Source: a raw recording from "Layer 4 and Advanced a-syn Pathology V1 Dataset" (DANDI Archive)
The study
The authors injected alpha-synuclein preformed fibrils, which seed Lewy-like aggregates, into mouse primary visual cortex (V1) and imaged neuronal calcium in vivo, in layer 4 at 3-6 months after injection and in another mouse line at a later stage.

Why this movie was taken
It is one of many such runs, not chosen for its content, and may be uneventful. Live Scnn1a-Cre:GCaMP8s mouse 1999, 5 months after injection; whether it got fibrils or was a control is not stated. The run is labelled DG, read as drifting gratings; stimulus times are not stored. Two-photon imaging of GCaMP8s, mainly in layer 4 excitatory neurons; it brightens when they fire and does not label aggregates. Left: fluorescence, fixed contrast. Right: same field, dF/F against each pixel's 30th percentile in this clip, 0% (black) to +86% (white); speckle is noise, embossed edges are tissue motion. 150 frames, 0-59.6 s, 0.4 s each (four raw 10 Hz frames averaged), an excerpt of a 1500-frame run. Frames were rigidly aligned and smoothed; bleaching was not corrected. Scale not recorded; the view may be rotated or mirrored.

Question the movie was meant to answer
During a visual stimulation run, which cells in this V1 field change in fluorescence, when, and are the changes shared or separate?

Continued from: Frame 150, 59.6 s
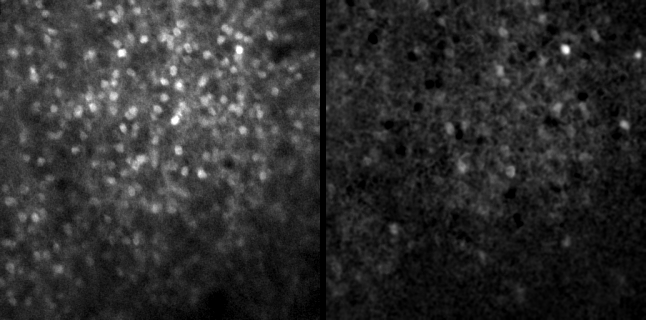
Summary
Layer 4 excitatory neurons in V1 receive thalamic and local input. Spikes admit calcium, which GCaMP8s reports as rapid brightening followed by slower decay. Here, scattered neurons changed activity on top of a repeatedly rising and falling neuropil signal. The mesh was raised at 0, 0.8 and 2.0 s, collapsed within 0.4 s each time, then climbed in stages to 4.0 s. Further surges came at 12.0, 13.2, 19.2-20.4, 22.4, 28.0, 29.2, 35.6, 43.2, 46.4, 55.2, 57.6, 58.8 and 59.6 s, at uneven intervals, with near-silence around 36.8, 42.4, 49.2 and 53.6 s. Such fast collapses fit calcium clearance, since jGCaMP8s halves in about 200 ms in mouse brain (PMC10060165). The tissue moved at times, but mesh level did not follow its sideways displacement.

Individual neurons were clearer. One peaked alone at 12.4 s as the mesh fell. Three widely spaced cells fired from 13.2 s, a right-of-centre and central group at 29.2 s, and a scattered group from 43.2 s. A close pair was active together from about 34 to 42 s. Many cells faded over a second or more, as calcium clearance after slowing spikes predicts. No sign of fibril pathology can be read here.

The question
The movie answers this partly. Changing, scattered subsets of layer 4 somata are active, and their changes are at least partly separate. At 2.4 s cells stay bright as the mesh falls; at 12.4 s one brightens against a falling mesh; at 36.4 s the close pair and an upper-right cell stand out on an almost black field. Others are shared: several groups (13.2, 29.2, 43.2 s) begin with a mesh surge and outlast it, suggesting common drive without proving it. The mesh surges themselves are broad but not uniform, stronger on the left at 20.0 s and on the right at 29.2 s, so they are probably at least partly neural. Their timing shows no reliable rhythm in this minute. Without stimulus times, no cell can be called grating-responsive, and the dim lower corner cannot be judged silent.

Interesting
1. Dark somata appear in the mesh surges because they brighten less than the mesh, not because they dim. Quiet cells in driven neuropil explain this, and in mouse V1 layer 2/3 neuropil fluctuations are known to be coherent over hundreds of micrometres (PMC5519560). Yet even the somata brightest relative to their surroundings follow about 70% of the fractional mesh change, more than spilled light should give, so co-activity or a common brightness fluctuation may add to it. I am confident that they do not dim, less sure of the mixture. Tracking running and pupil, with a calcium-independent red marker and a record of laser power, would separate these.

2. The close pair near the top was active together for seconds, one member joining about 3 s after the other's peak. They might share input, excite each other or contaminate each other's signal. I am fairly sure of the sustained activity, not of coupling. Repeated trials with neuropil-corrected traces would test co-activity; paired recording or single-cell photostimulation would test connection.

3. Surges recruit different regions, for example the left at 20.0 s and right of centre at 29.2 s, with local groups of somata. A visual stimulus covering part of the retinotopic map, or local recurrent excitation, could do this; I am fairly confident of the regional difference, not of its cause. Stimulus times, a retinotopic map and repeated trials would decide.

